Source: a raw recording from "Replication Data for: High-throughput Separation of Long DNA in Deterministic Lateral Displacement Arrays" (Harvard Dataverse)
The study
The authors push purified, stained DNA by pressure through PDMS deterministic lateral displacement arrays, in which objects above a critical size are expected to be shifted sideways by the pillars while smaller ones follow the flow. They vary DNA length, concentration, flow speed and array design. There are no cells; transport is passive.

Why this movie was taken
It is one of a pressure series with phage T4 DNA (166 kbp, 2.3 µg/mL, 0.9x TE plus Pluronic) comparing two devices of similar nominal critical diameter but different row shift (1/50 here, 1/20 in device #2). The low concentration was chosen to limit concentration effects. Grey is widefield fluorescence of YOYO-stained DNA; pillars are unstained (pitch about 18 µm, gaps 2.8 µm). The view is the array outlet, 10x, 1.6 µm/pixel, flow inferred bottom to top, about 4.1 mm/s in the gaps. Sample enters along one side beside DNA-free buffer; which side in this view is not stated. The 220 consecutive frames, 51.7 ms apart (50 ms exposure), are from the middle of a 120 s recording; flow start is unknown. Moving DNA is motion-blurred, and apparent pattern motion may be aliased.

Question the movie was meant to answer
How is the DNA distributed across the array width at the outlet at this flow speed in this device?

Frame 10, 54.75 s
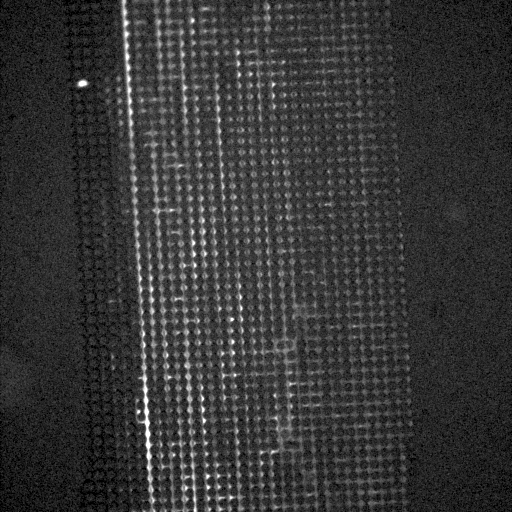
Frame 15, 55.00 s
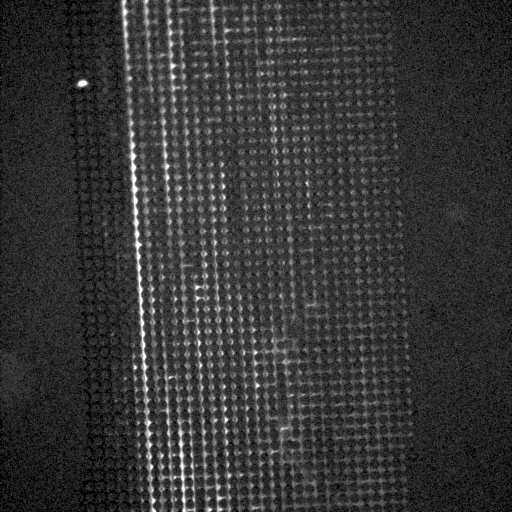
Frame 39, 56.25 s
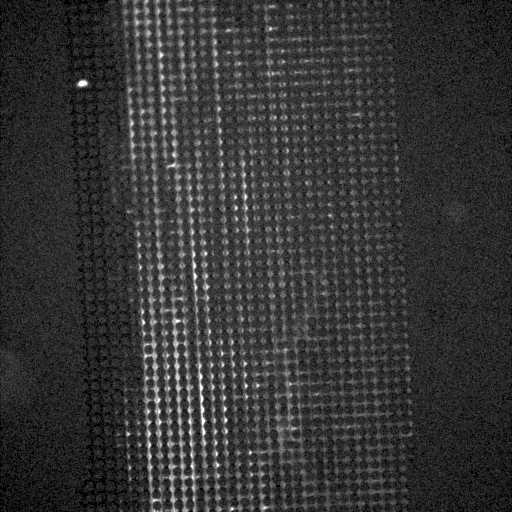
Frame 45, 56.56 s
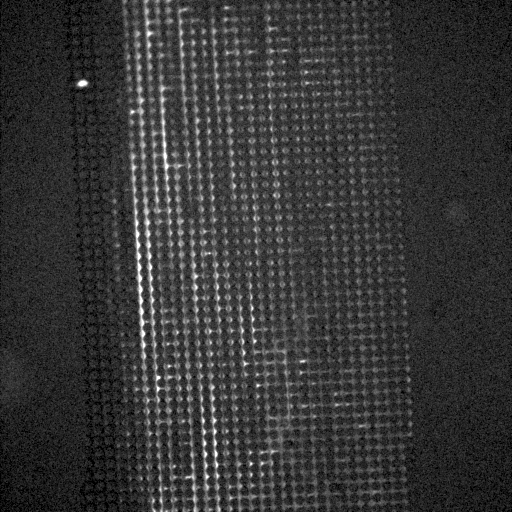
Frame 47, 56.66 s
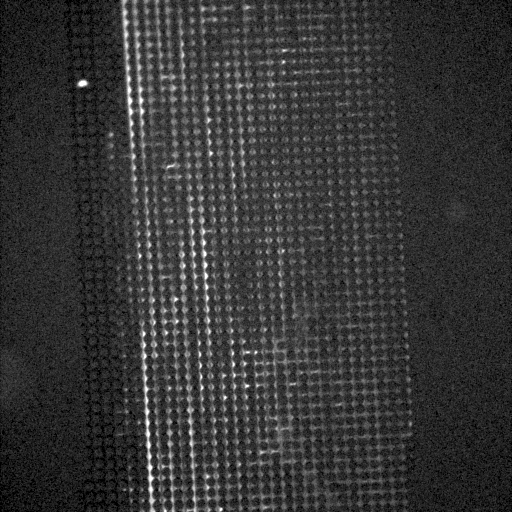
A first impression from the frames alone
The bright column-following packets may be multi-molecule clumps riding over a dimmer background of single molecules. Seen: bright streaks and trains stand well above the steadily lit columns, and some end abruptly, such as the edge lane at 58.00, 59.40 and 60.28 s and inner streaks at 54.90 and 65.61 s. DNA moving about 150 µm per exposure should blur the front of a continuous train over eight or nine pillars. A sharp end is easier to get from a compact bright leader that draws its own streak. Calculation from the background: 2.3 µg/mL of 166 kbp DNA is roughly 0.013 molecules per µm³, or about two molecules per pillar cell per µm of channel depth if the pillars are round and about 15 µm wide. One molecule smeared over eight cells would barely show against that. Inference: if local concentration is near the feed value, the visible packets contain many molecules. Clumps should be bumped more strongly than single coils, so the bright lanes and the broad dim tail could be two sorted populations. The brightness shares would then mix them. The notes leave clumps open as a cause of the trains but do not count molecules.

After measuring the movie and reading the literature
Bright DNA streaks exceed single-molecule chance fluctuations
In one DNA-sorting recording the bright moving streaks fluctuate more than independent single DNA molecules should, as if DNA travelled in groups of about five that sometimes overlap, provided an indirect estimate of the number of molecules in view is right.

The question was whether the bright streaks are single T4 molecules, long trains or clumps. What could not be tested comes first: no single-molecule brightness was available in this device, streaks overlap too much to test quantisation, and sample treatment and pressure order cannot be varied.

The observation holds. Streaks move with the flow, the named inner streaks are about one exposure of travel long, and the edge-lane ends are moving fronts. In 10 of 10 lanes the ends are as steep as simulated compact objects and steeper than trains of 84 pixels or more. The edge lane also carries longer trains.

The interpretation holds in part. The paper's flow figures imply about 130 T4 molecules per pillar row (inference). Simulated single molecules at that density never produced an excess above a quarter of a row's light, in 8 of 8 lanes; the recording did so in 15-48 of 220 frames in 8 of 8. Independent groups of five reproduced it. This corrects the simple clump picture: the most striking streaks can be chance overlaps of small groups, not single clumps of tens of molecules. If the row held only about 39 molecules, average carriers would be single.

Across pressures, carrier light per row is 0.0112, 0.0481, 0.0527 and 0.0256 at 10, 50, 200 and 500 mbar. The rise above 10 mbar is seen in 5 of 6, 8 of 8 and 8 of 15 bright lanes, but the fall at 500 mbar speaks against a simple increase with speed. There is one recording per pressure, and file numbering suggests 10 mbar came last.

Could excerpting or averaging have made it? Averaging the slower movies to the same blur did not raise their values. The excerpt is 11 s from the middle of one run, so slow inlet changes cannot be excluded.

Sorting: packet light lies left of the background, toward the displaced side, by more than an equal-carrier null predicts. This happens at 4 of 4 pressures, so ordinary sorting by DNA length could explain it. Carriers dim toward the right tail even with constant background removed; this is a gradient, not two clean classes.

Mechanism is open: feed clumps, loose dense patches, flow-driven bunching and release from fouled pillars all remain. The source paper proposes 'super-molecules' for concentrated samples and calls its dilute stream in 4.9x TE stable. What is left as new is a fluctuation count suggesting small groups in the dilute 0.9x TE recordings. Device 2 was not measured.

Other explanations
1. Chance fluctuations of independent single T4 plus exposure blur: 0.2. Against: 0 of 8 simulated lanes reach the observed excess. For: depends on an inferred molecule count only about 3-fold from making it true.
2. Loose dynamic patches (hydrodynamic, viscoelastic, transient entanglement): 0.35. For: packet correlation falls to 0.35-0.46 by 254-290 px, though velocity spread also does this. Against: compact ends; C/C* about 0.15.
3. Clumps or concatemers in the feed: 0.2. For: heating is described only for lambda DNA. Against: 10 mbar carriers are near one molecule; but file numbers suggest 10 mbar was run last, so age and pressure are confounded.
4. Capture and release at fouled upstream pillars: 0.2. Stuck material is visible; the upstream array is out of view, untested.
5. Aliasing, saturation or exposure averaging alone: 0.05 (see controls in tried_and_rejected).

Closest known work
Nearest: PMC9611613 (source paper, opened). Same device and DNA; density pulses and the super-molecule idea, but for concentrated T4. Left as new: a fluctuation count in the nominally dilute 0.9x TE recordings suggesting multi-molecule carriers. PMC10893274 (opened, passages): waves at 400 µg/mL lambda DNA, C/C* about 4; it attributes low-speed vertical stripes to sample concentration fluctuations plus inlet viscoelastic focusing, which could also apply here. PMC10603618 (opened, passages): viscoelastic waves above overlap concentration. Neither passage counts molecules per packet. Searches for flow-induced DNA aggregation found nothing closer.

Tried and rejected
Exposure averaging as the source: averaging frames to 84 px of travel left the carrier share at 0.0067 (10 mbar, was 0.0112), 0.0488 (50) and 0.0575 (200), so blur does not create it. Threshold bias in the packet centroid: equal-carrier null gives 242 px at 500 mbar, observed 191, so the shift is not bias; but it occurs in 4 of 4 pressures including 10 mbar (127 versus 180), so it does not identify flow-made clumps. Static background as the cause of the dim tail: the moment ratio free of constant background still falls. Long trains for inner streaks: rejected, kept in part for the edge lane. Sideways wander: neighbour correlations mostly within 0.15, 0.25 at one edge pair. Estimator noise: simulated 1, 3, 10 returned 0.46-1.84, 1.6-6.5, 6.0-15.1. A box-window single-molecule null was wider (99% at 0.139-0.154, maximum 0.262), still below the named streaks' 0.29-0.53. Raising the threshold to 'named streak = one clump': rejected.

